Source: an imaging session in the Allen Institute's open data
# Familiar pictures quieten VIP cells, and the surge to new ones fades within minutes

A mouse is running on a wheel and watching a picture flash on a screen. The picture is new to it today, and the VIP interneurons of its visual cortex are busy. Then the picture is replaced by one it knows from training. Within about two seconds most of that activity is gone, even if the mouse runs on at the same speed. The cells end up quieter than they are in front of a blank screen, and they stay that way until a new picture comes back.

This recording caught the first hour in which one mouse saw six new pictures, mixed with two old ones. It shows the same cells carrying three kinds of history: whether a picture is known from earlier days, whether it is being met for the first time, and how many minutes have passed since it was last seen.

## The cells and the experiment

VIP cells, named for the vasoactive intestinal peptide they make, are inhibitory neurons concentrated in the upper layers of cortex. Other work has shown that they inhibit somatostatin interneurons, which in turn inhibit the excitatory pyramidal cells. An active VIP cell can therefore release its pyramidal neighbours from inhibition. Somatostatin cells inhibit VIP cells in return, so the two types can act as a seesaw (Millman et al., 2020, eLife). In the task used here, VIP cells are known to be driven in sessions with new pictures and suppressed in sessions with familiar ones (Garrett et al., 2020, eLife).

The Allen Institute imaged the calcium indicator GCaMP6f in 81 VIP cells (a few may be double counts) of a seven-month-old male mouse, 150 to 305 micrometres deep, about 11 times a second. There were 34 cells in primary visual cortex (V1) and 47 in three higher visual areas: 15 lateromedial (LM), 20 anterolateral (AL) and 12 anteromedial (AM).

A picture flashed for a quarter of a second every three quarters of a second, and the mouse earned water by licking promptly when it changed. Licking too early postponed the change. I call each unbroken run of one picture a visit. There were 173 visits, typically lasting 20 seconds for new pictures, which drew more early licks, and 10 for familiar ones. About one flash in 27 was skipped. Five minutes of grey screen came before and after the task, and a short looped film closed the session. The mouse was running for 86% of the hour.

Activity below means the percentage by which a cell's fluorescence stood above its baseline, after removing the glow of surrounding tissue. Background light makes these percentages underestimates, most of all in dim cells. Differences are in percentage points. All numbers come from this one session.

## Familiar pictures hold the cells below their blank-screen level

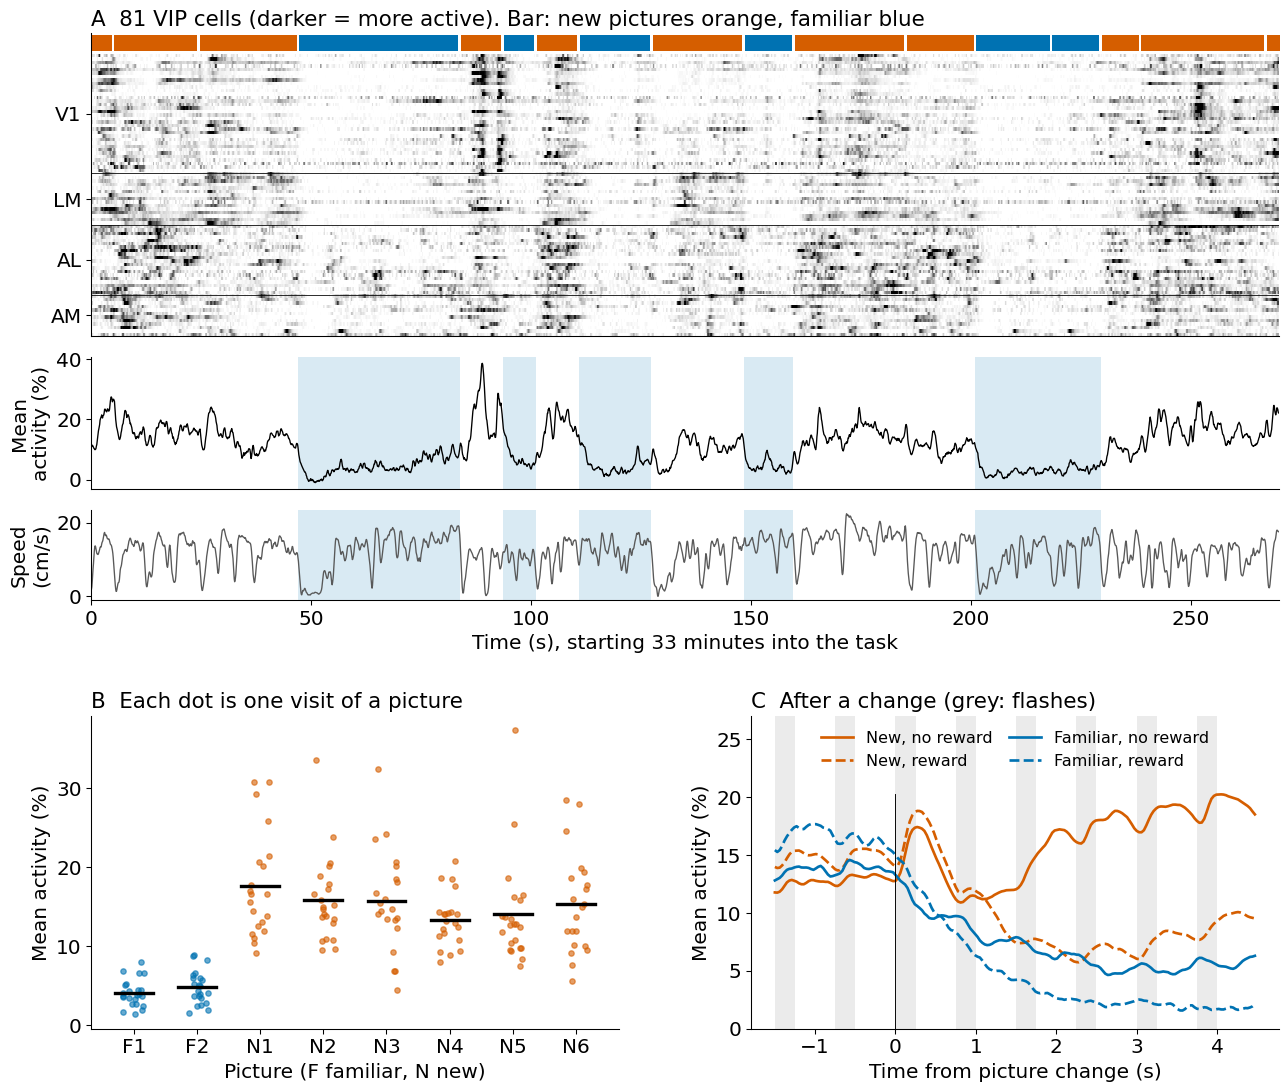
The population followed the kind of picture visit by visit (panel A shows a stretch with many switches). Mean activity was 15.3% during new pictures and 4.4% during familiar ones. The six new pictures ranged from 13 to 18%, and the two familiar ones gave 4 and 5% (panel B). Of the 81 cells, 76 were reliably more active with new pictures, including most cells in every area. No cell had a familiar picture as its favourite.

The switch was fast. The first flash of a new picture raised activity by 3.7 points within about a third of a second, and 60 cells reliably took part. The first flash of a familiar picture reliably excited none, although it too was a change that could earn water. When a familiar picture replaced a new one, activity fell halfway to its low level in 0.6 seconds (panel C).

Movement and arousal do not account for this. The mouse ran at 10.6 cm/s during new pictures and 10.4 cm/s during familiar ones. With fast running, no licking and a matched pupil size, activity was still 18% against 5%.

The grey screen changes how the difference should be read. At matched running speeds, activity was 10.8% on the grey screen before the task and 16.0% on the one after. New pictures gave 17.3% and familiar pictures 5.2%. In 63 cells, familiar pictures gave less than either grey period. In the extreme case, one LM cell stood at 157% on the final grey screen and 4% during familiar pictures. Much of the difference between new and familiar is therefore suppression by the familiar pictures. The grey periods also lacked the task, but suppression did not require it. The closing film, probably known from earlier sessions, gave 20% on its first showing and only 6% on later ones.

Somatostatin cells are a likely source of the suppression, though they were not recorded here. In V1 they respond more strongly to a pattern that has become familiar over days (Hayden et al., 2021, Journal of Neuroscience), which would tip the seesaw against VIP cells. Not all of the suppression need be learned, since high-contrast gratings also suppress VIP cells (Millman et al., 2020).

## The first meeting is special, mainly in V1 and LM

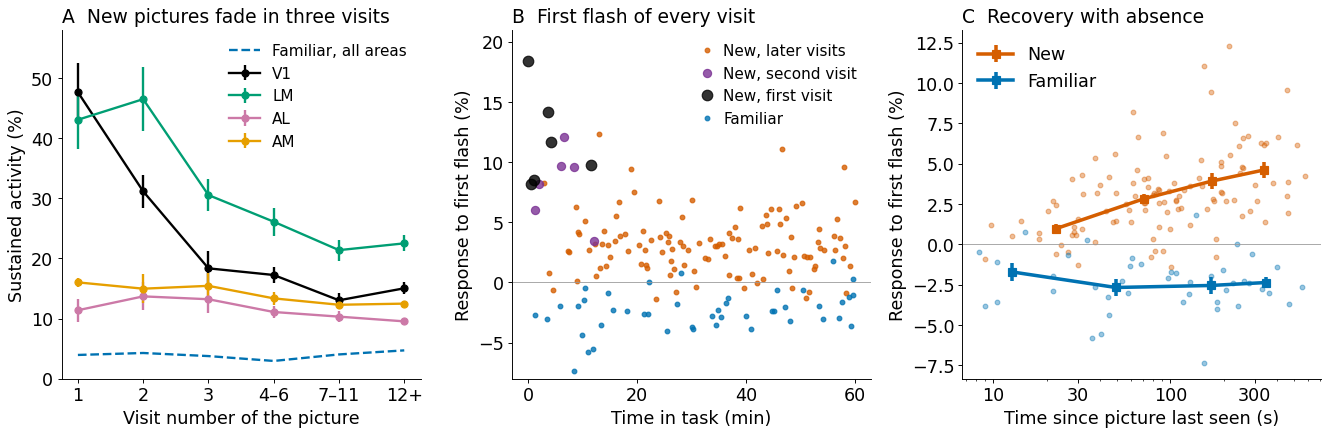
New pictures lost much of their force almost at once. Sustained activity, measured while the mouse ran during roughly the first ten seconds of a visit, was 33% on a picture's first visit, 27% on its second and 19% on its third. Later visits averaged 15%. The response to the opening flash of a visit fell from 11.8 points to 8.2 and then 4.5. All six pictures declined. Their first two visits amounted to only 40 to 93 flashes each, or 10 to 23 seconds of actual viewing.

The areas differed (panel A). V1 cells fell from 48% on first visits to 15% from the fourth visit on. LM cells fell from 43% to 23%, starting one visit later. AL cells hardly changed, from 11% to 10%, and AM cells went from 16% to 13%. At these sites the large sustained surge belonged to the two areas earliest in the visual pathway, although the opening response halved in AM too.

The excitement of starting the task, or a slowly shifting focus, could mimic such a decline. But two pictures that first appeared about four minutes in each sustained 30%, while a picture on its fourth visit, shown between them, gave 12%. Resting brightness drifted in many cells, yet the decline held in the 32 where it stayed steady.

One picture happened not to appear until 11.5 minutes in. Its first flash raised activity by 9.8 points, when the other new pictures were by then averaging 3.5 (panel B). V1 cells sustained 35% for the newcomer and 18% for the others, but LM cells showed no sustained surge, at 21% against 29%. Overall the newcomer drew less sustained activity than any earlier debut, so some of the fading probably spreads across pictures or belongs to the start of the task.

Then the fading nearly stopped. From the third visit on, the opening response showed no trend with time. In the last 20 minutes, after hundreds of flashes of each, new pictures still gave 13% against 5% for familiar ones. A fast process, perhaps a weakening of the excitatory synapses that a picture uses, removes the first surge. Turning a picture into one that suppresses VIP cells seems to take something more, which an hour of viewing did not supply. Further days of exposure, or sleep, are candidates.

## The cells register how long a picture has been away

The response that remained depended on the recent past (panel C above). Across 116 returns of new pictures, from the third visit on, the opening flash raised activity by 1.0 point if the picture had been gone for under 30 seconds. It gave 2.8 points after 30 to 100 seconds, 3.9 after 100 to 250 seconds, and 4.6 after longer absences. Each doubling of the absence added about 0.9 points.

The rank correlation between absence and response was 0.49, higher than in any of 5,000 shuffles. It appeared in both halves of the session, and more weakly among absences longer than a minute. It survived allowance for running speed, pupil size, recent reward and the activity just before the change. The effect was clearest in V1 and LM and uncertain in AL. Sustained activity recovered as well, from 12.5% after the shortest absences to 17.5% after the longest.

Familiar pictures showed no such recovery. After more than four minutes away they suppressed the cells as well as ever.

Other pictures kept flashing during every absence, so the cells were not simply resting. The trace must belong to the particular picture, and it outlasts dozens to hundreds of intervening flashes. Slow recovery from adaptation in picture-selective excitatory inputs would produce this. Whether elapsed time or the intervening pictures erase the trace cannot be told here. Even the longest absences did not restore the average response to the size of a first meeting.

## The cells also say which new picture it is

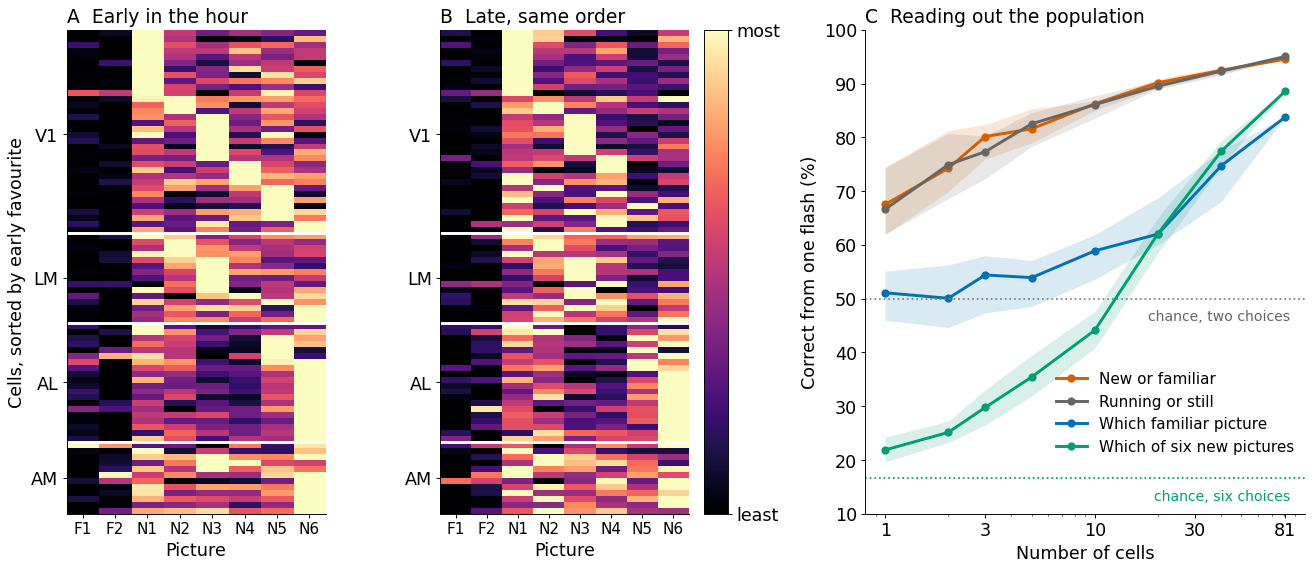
VIP cells are usually described as broadly tuned (Mesik et al., 2015, Frontiers in Neural Circuits). These were broad, in that 67 cells were more active for every one of the six new pictures than for the familiar pair. But 69 cells also distinguished reliably among the six. In those cells the favourite, chosen on separate visits, typically raised activity above the familiar level 2.2 times as much as the other five.

The preferences lasted (panels A and B). Fifty of the 69 cells had the same favourite early and late in the hour, where chance would give about 14. A typical cell's early and late profiles correlated at 0.86, against 0.87 when visits were divided at random. The pattern was present from the outset: a readout trained on later visits named the picture on 84% of flashes during first visits. Experience turned the response down and left the pattern largely intact.

Novelty could be read from a handful of cells, but identity took dozens (panel C). On single flashes from visits the readout had not seen, one typical cell told new from familiar 68% of the time, three cells 80%, twenty 90% and all 81 cells 95%. Naming one of the six new pictures, where chance is 17%, succeeded 44% of the time with ten cells, 77% with forty and 89% with all. Speed, licking, pupil, gaze and brain movement together managed 17%. The suppressed population was not empty of information either, since it told the two familiar pictures apart 84% of the time.

Neighbours tended to agree. Fourteen of the 20 AL cells favoured one picture, and eight of the 15 LM cells favoured another. The surrounding mesh of VIP fibres had the same favourites, so shared light may exaggerate the agreement among dim cells. The simplest account is that each VIP cell pools nearby excitatory cells and inherits whatever that patch of cortex sees in the picture. If so, a new picture would lift inhibition in its own particular set of places.

## Running multiplies the response to new pictures

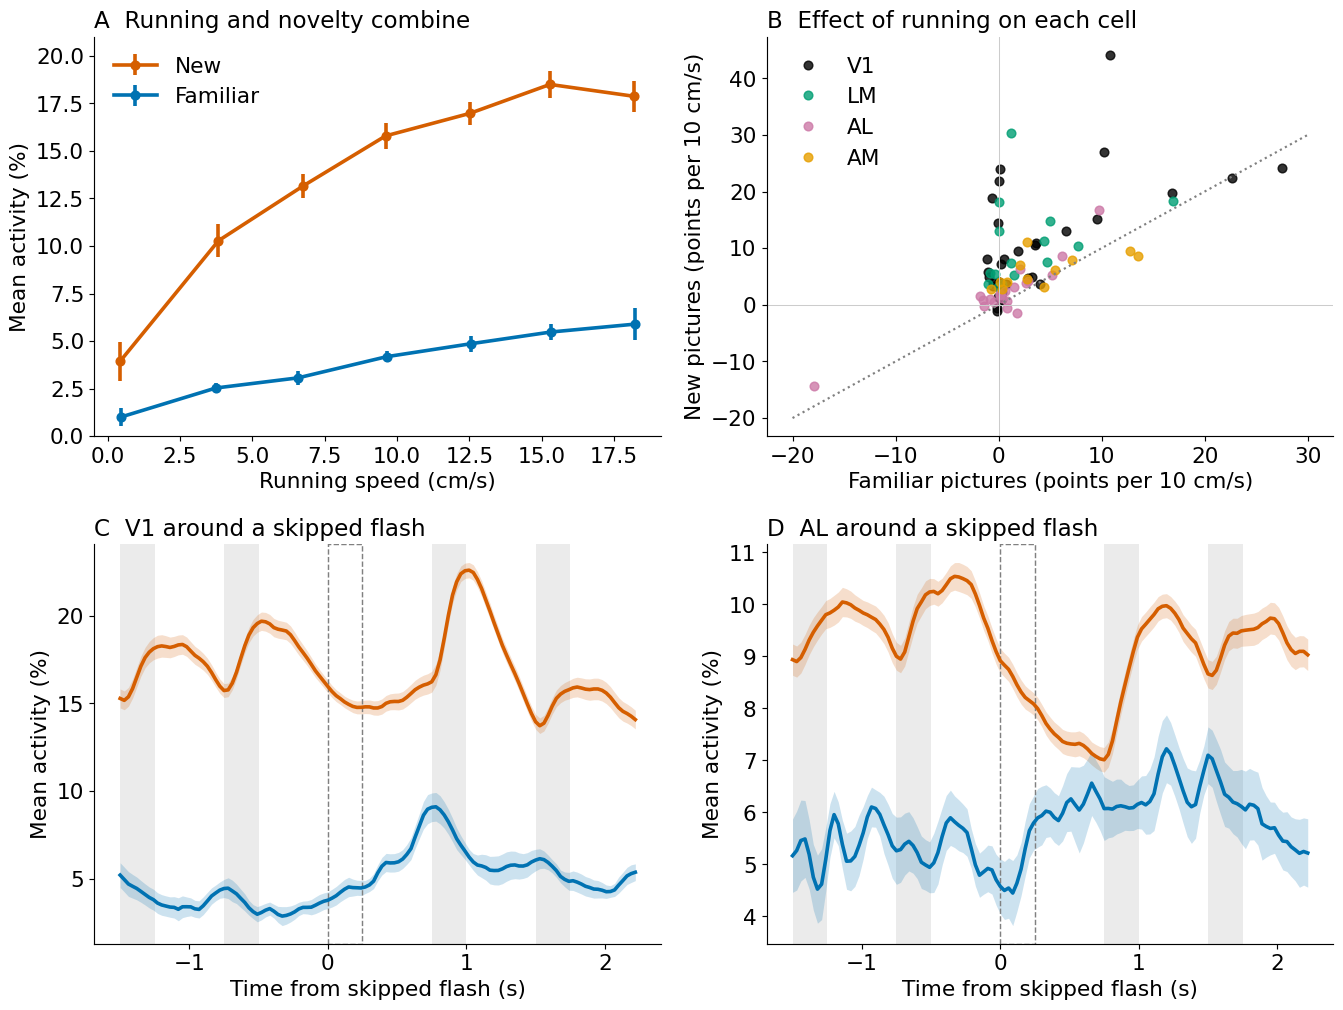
Running is known to excite VIP cells, in part through acetylcholine from the basal forebrain (Fu et al., 2014, Cell). Here its effect depended on the picture (panel A). With new pictures, activity climbed from 3.9% when the mouse stood still (5 to 6% leaving out one long pause) to 18.5% at about 15 cm/s. With familiar pictures it climbed from 1.0% to 5.5%. The slope was 2.8 times steeper for new pictures (95% interval 1.9 to 4.0). A new picture seen at a standstill gave about as little activity as a familiar one seen at a run.

Running reliably excited 68 cells during new pictures and 33 during the less frequent familiar ones. The cells were not all alike (panel B). Of the 40 most sensitive to speed during new pictures, 14 lost nearly all of that sensitivity during familiar pictures, while 11 kept most of it. AL cells were the least sensitive, gaining 2 points per 10 cm/s against about 10 in V1 and LM. Ten cells sufficed to tell running from standing 86% of the time. The picture code itself weakened without movement: the six new pictures were identified on 95% of flashes during running and 47% at a standstill.

This mouse mostly stopped in order to lick, so stillness, licking and a narrowing pupil came together. Allowing for licking, pupil size and time within the visit nearly halved the slope, though 56 cells still showed it. The controlling factor may be a broader active state, of which speed is one sign. A firing threshold could explain the multiplication, if many cells need both the state input and an unsuppressed visual input before they fire much.

## New flashes excite, familiar flashes suppress, and gaps bring a ramp

In V1, each new flash pushed activity up to a peak at 0.3 seconds. Each familiar flash pushed it down, and it crept back until the next one. LM cells had their own timing. With repeated flashes of a new picture, 11 of 15 peaked at least 0.2 seconds after the picture had vanished, compared with 6 of 34 in V1. They may respond to its disappearance, or escape from inhibition when it ends.

When a familiar flash was skipped, V1 activity ramped from 4.2% to 8.2% over the gap, rising in 18 of 20 such gaps (panel C). LM did much the same. This is the ramp that Garrett and colleagues described in wholly familiar sessions. When a new flash was skipped, the V1 average barely moved and AL activity sank (panel D). Overall, 29 cells fell and 11 still ramped. The ten V1 cells that climbed most in familiar gaps, by 10 points, still climbed by 4 in new ones. New pictures thus weakened or masked the ramp without abolishing it.

The ramp is often read as a signal of violated expectation. In familiar gaps, however, it was still below the grey-screen level when the next flash cut it short, and slow release from the last flash's suppression would explain it just as well.

The new picture that ended a gap raised V1 activity by 5.2 points, twice as much as an ordinary repeat and as much as a real change. The mouse was fooled too. If it had not just been licking, it licked at 55 of 70 such flashes, against 22% of ordinary new repeats. It licked at only 1 of 11 familiar flashes that ended a gap. My guess is that the mouse was using the strength of a fresh visual response as one cue for change.

## The cells do not mark success, and they fall quiet after reward

By the task's rules the mouse performed poorly, catching 84 of 167 changes and licking at 7 of 24 sham changes, in which the picture stayed the same. Yet it licked within 1.5 seconds of 118 of the 123 changes to a new picture, against 9 of 18 shams with new pictures. For familiar pictures the counts were 26 of 44 changes and none of 6 shams. It licked freely at new pictures anyway, but it seems to have noticed most of their arrivals and often answered too late. Its licks came at a median of 0.70 seconds for new pictures and 0.49 for familiar ones, against a deadline of 0.75.

The opening VIP response did not reliably separate timely answers from the rest, at 3.4 points on hits and 3.7 on misses. Nor was it needed for detection, because the mouse caught 21 changes to familiar pictures while the population was falling.

Reward excites most VIP cells across the cortex in mice learning a sound task (Szadai et al., 2022, eLife). Here it was followed by a lull (first figure, panel C). Two to four seconds after a rewarded new picture, activity was 6%, against 18% after an unrewarded one, and 72 cells were reliably lower. The mouse had slowed to drink, which predicts about half of the drop and could hide a small reward signal. The rest may reflect drinking itself, or the calmer state that its narrowing pupil suggests. A single AL cell did the reverse. It was also the one cell strongly suppressed by running.

## What this suggests about the circuit

In this mouse, VIP activity behaved roughly like the product of two things: how active the animal was, and how little the current picture had been seen. Long-familiar pictures pushed the cells below their blank-screen level. Recent viewing turned them down for minutes. If they release pyramidal cells as other work indicates, that release would be greatest when a moving animal meets something it has never seen, which is a sensible time to permit learning.

That last step is conjecture, since neither pyramidal nor somatostatin cells were recorded. Familiarity also rests on only two pictures, whose content could contribute to their effect, and each area was sampled at one small site. The fading and recovery are free of the first worry, because there each picture is compared with itself.

